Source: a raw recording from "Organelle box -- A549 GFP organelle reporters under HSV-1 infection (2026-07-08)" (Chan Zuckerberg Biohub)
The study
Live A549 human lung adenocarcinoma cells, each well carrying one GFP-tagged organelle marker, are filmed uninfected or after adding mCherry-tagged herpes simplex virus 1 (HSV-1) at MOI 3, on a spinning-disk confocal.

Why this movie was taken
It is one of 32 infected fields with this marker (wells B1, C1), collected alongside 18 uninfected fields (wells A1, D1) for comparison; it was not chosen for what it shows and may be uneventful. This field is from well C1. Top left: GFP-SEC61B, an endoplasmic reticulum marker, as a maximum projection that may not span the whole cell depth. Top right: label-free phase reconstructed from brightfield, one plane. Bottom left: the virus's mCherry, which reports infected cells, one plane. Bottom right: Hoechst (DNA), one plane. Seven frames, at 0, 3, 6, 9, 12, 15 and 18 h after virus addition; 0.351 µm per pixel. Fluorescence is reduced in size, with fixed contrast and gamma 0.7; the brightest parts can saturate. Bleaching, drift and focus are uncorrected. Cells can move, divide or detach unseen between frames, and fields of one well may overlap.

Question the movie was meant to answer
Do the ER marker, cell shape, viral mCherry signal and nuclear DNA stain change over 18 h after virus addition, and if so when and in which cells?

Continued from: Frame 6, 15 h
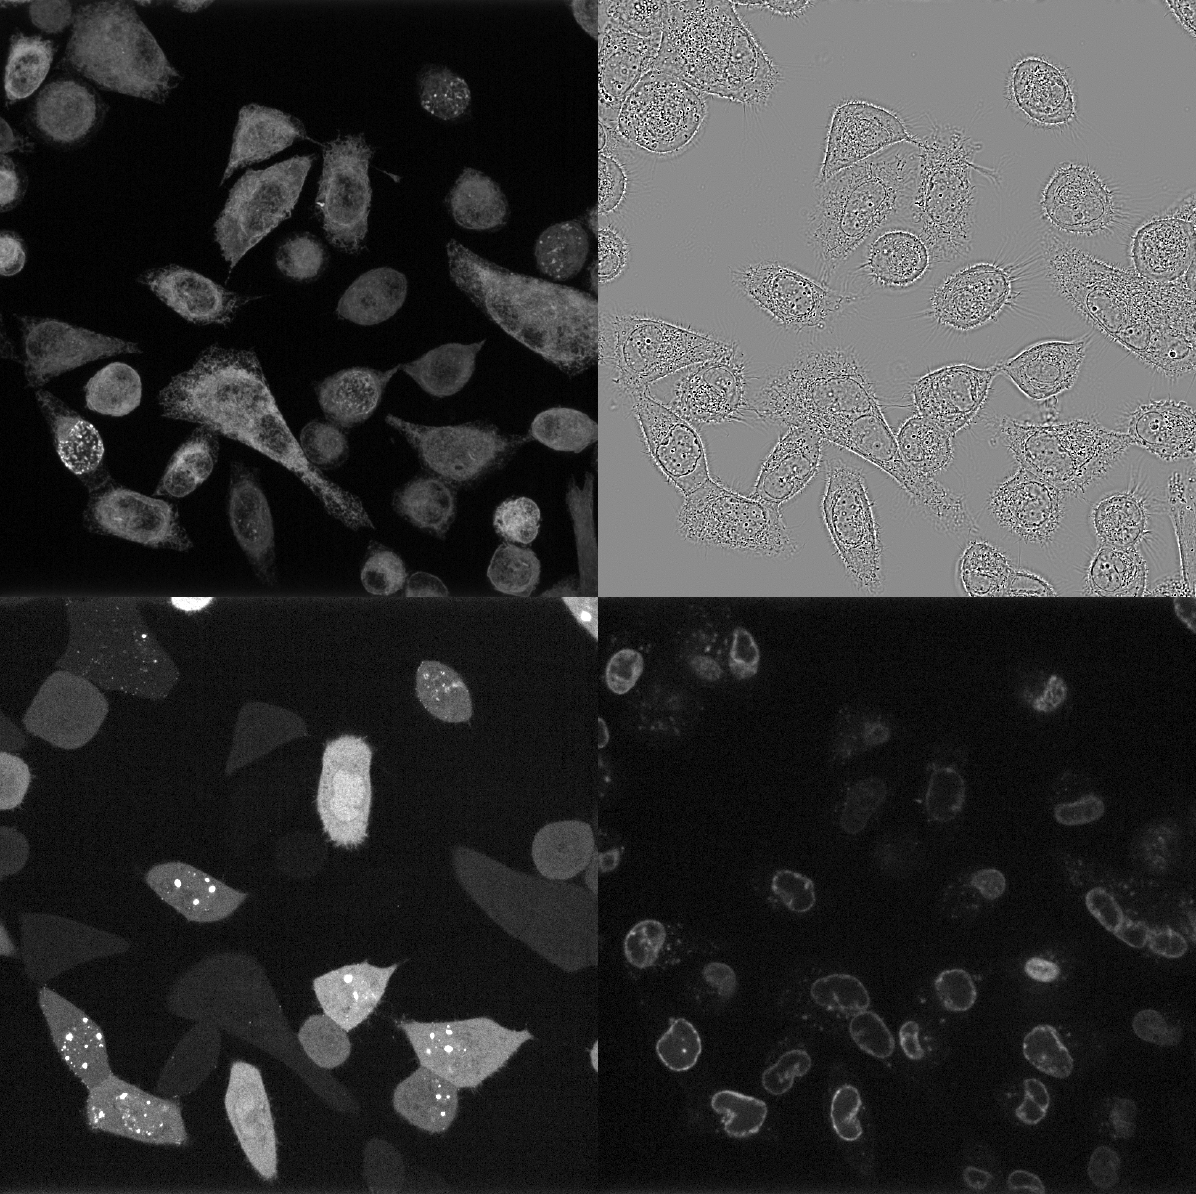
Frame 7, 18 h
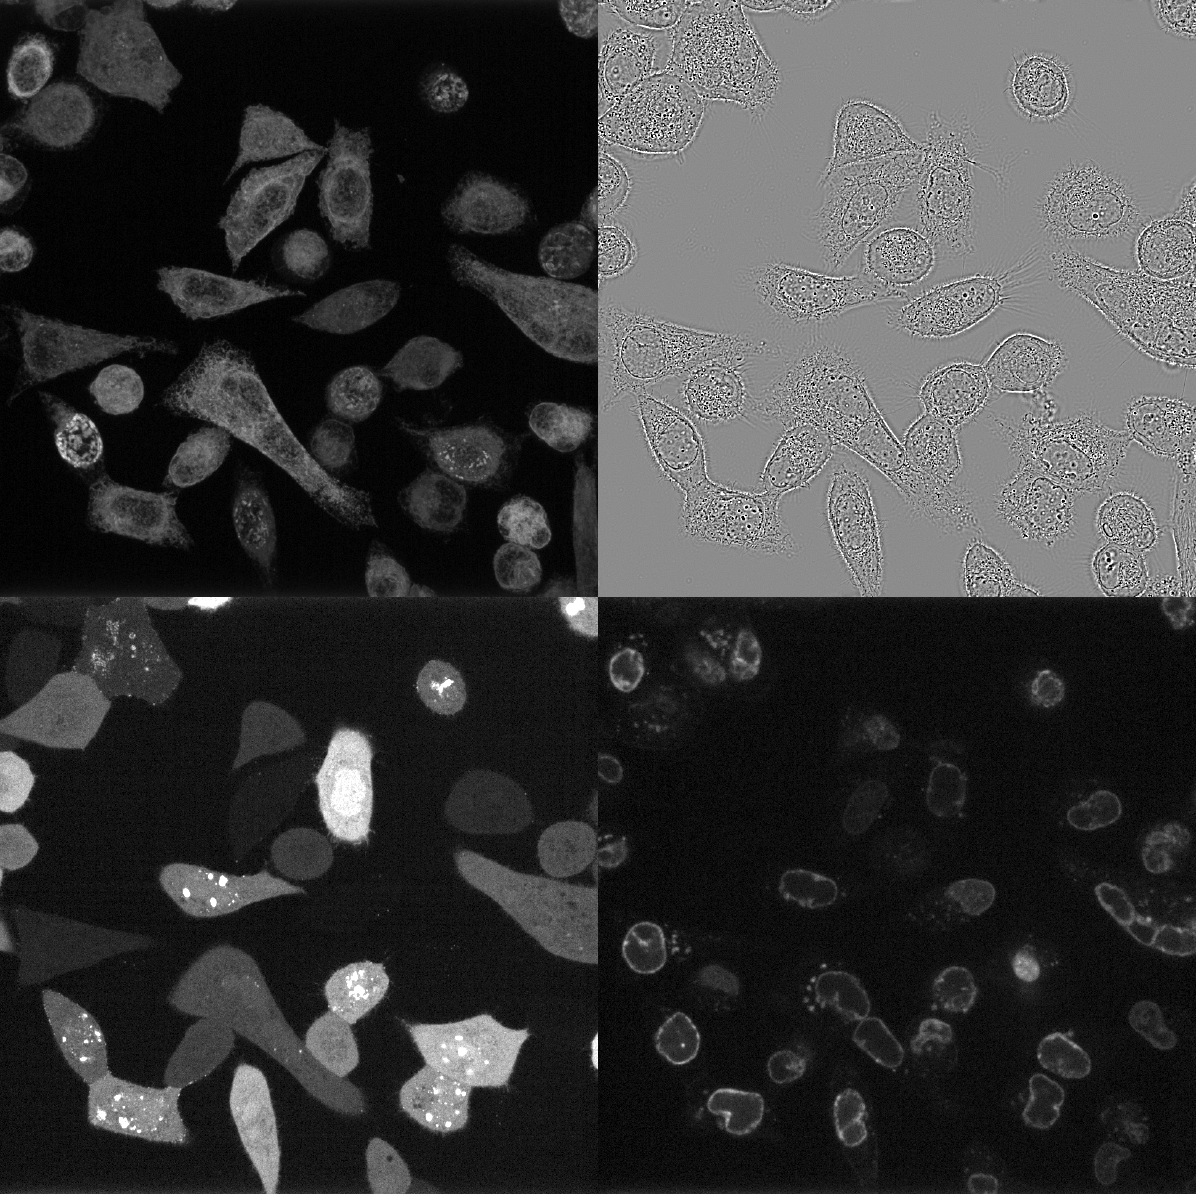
Infection is still spreading through the field and advancing within cells, with no clear lysis. The round cell below the upper cluster brightens, while its middle cell and the freshly re-spread cell to the right become faintly mCherry-positive. The latter's nucleus already had a moderate Hoechst rim at 15 h, as did that of an oval cell beyond the island that is also now faintly positive; both rims have sharpened, so chromatin displacement came before detectable reporter in these cells. The spindle-shaped cell above the island's centre and several small cells remain negative. Brightening along the entire two-nucleus cell further favours shared cytoplasm.

Viral bodies are remodelling in different directions. The isolated upper-right cell gathers its puncta into one branched body, whereas the bright central cell, which has rounded up, now holds many clustered bodies instead of a few. Coalescence is therefore not a uniform maturation step.

SEC61B spots become coarser in the upper cell of the joined pair, multiply over the slender cell's nucleus, where only a few were present at 15 h, and emerge over the nucleus of the large right-hand positive cell. The slender cell lacks mCherry bodies, and the brightest upper-cluster cell lacks ER spots, so crossover cannot generally explain them; late nuclear-envelope or ER remodelling is likelier.

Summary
HSV-1 expresses and replicates its genome in the nucleus and uses host membranes, including the ER, to make new virus. At 0 h these A549 cells had reticular ER, mottled chromatin and no detectable mCherry. A few cells retracted by 3 h and many by 6 h, compacting their ER, before any reporter appeared; some later re-spread. Across the field the ER-filled area fell from about 56% to 35%, mostly between 3 and 9 h, and it also fell in two other infected fields while three uninfected fields kept spreading. mCherry crossed detection between 6 and 9 h in a minority of cells, then brightened and reached most cells by 18 h. That staggered onset could reflect genome dose, slow starts (onset can vary by more than 3 h between cells, PMC5671993) or secondary spread. From 9 h, Hoechst increasingly formed rims around dim interiors, probably as replication compartments displaced host chromatin (PMC6832731); by 15 h even faintly positive cells had them, and two cells showed them before their mCherry. Some infected cells accumulated mCherry bodies, whereas others stayed diffuse. By 15 h SEC61B had gathered into bright spots over some infected nuclei, and more cells showed this at 18 h. No clear lysis appeared.

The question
Yes, all four change, in sequence. Cell shape changes first, in a few cells at 3 h and many at 6 h. The comparison with uninfected fields links that retraction to the infected wells, but it is reversible in single cells and precedes mCherry, so it does not identify infected cells one by one. Viral mCherry appears at 9 h and is in most cells by 18 h. Hoechst changes from mottled to strongly rimmed from 9 to 18 h, mainly in positive cells; the uninfected nuclei examined stay mottled or only weakly edged, and some enter mitosis. ER compaction follows cell shape; the more specific SEC61B spots appear at 15 and 18 h in a subset of positive cells and not over uninfected interphase nuclei. Few wells, three-hour gaps, single-plane Hoechst and unseen viral genomes limit timing and causation, and an effect of the inoculum itself on early retraction is not excluded.

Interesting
SEC61B gathers over only some infected nuclei, including the slender cell and a round cell without mCherry bodies, and the spots do not coincide with bodies elsewhere. This could be late nuclear-envelope folding, possibly linked to capsid egress, or ER aggregation. I am confident of the spots, not their nature. Lamin and capsid staining with electron microscopy would test it.

Bright positive cells differ in reporter organization: some build bodies, while the slender cell stays diffuse and the brightest upper-cluster cell concentrates mCherry in its nucleus. These may be different infection stages or outcomes. The difference is clear; its cause is uncertain. Identifying the tagged protein, filming every few minutes and staining capsid and late proteins would help.

Two central cells that looked separate at 9 h share one ER outline from 12 h, and mCherry then rises along both. This suggests fusion, with moderate to low confidence because overlap remains possible. Photobleaching one end, membrane labelling, or mixing differently labelled cells would test it.

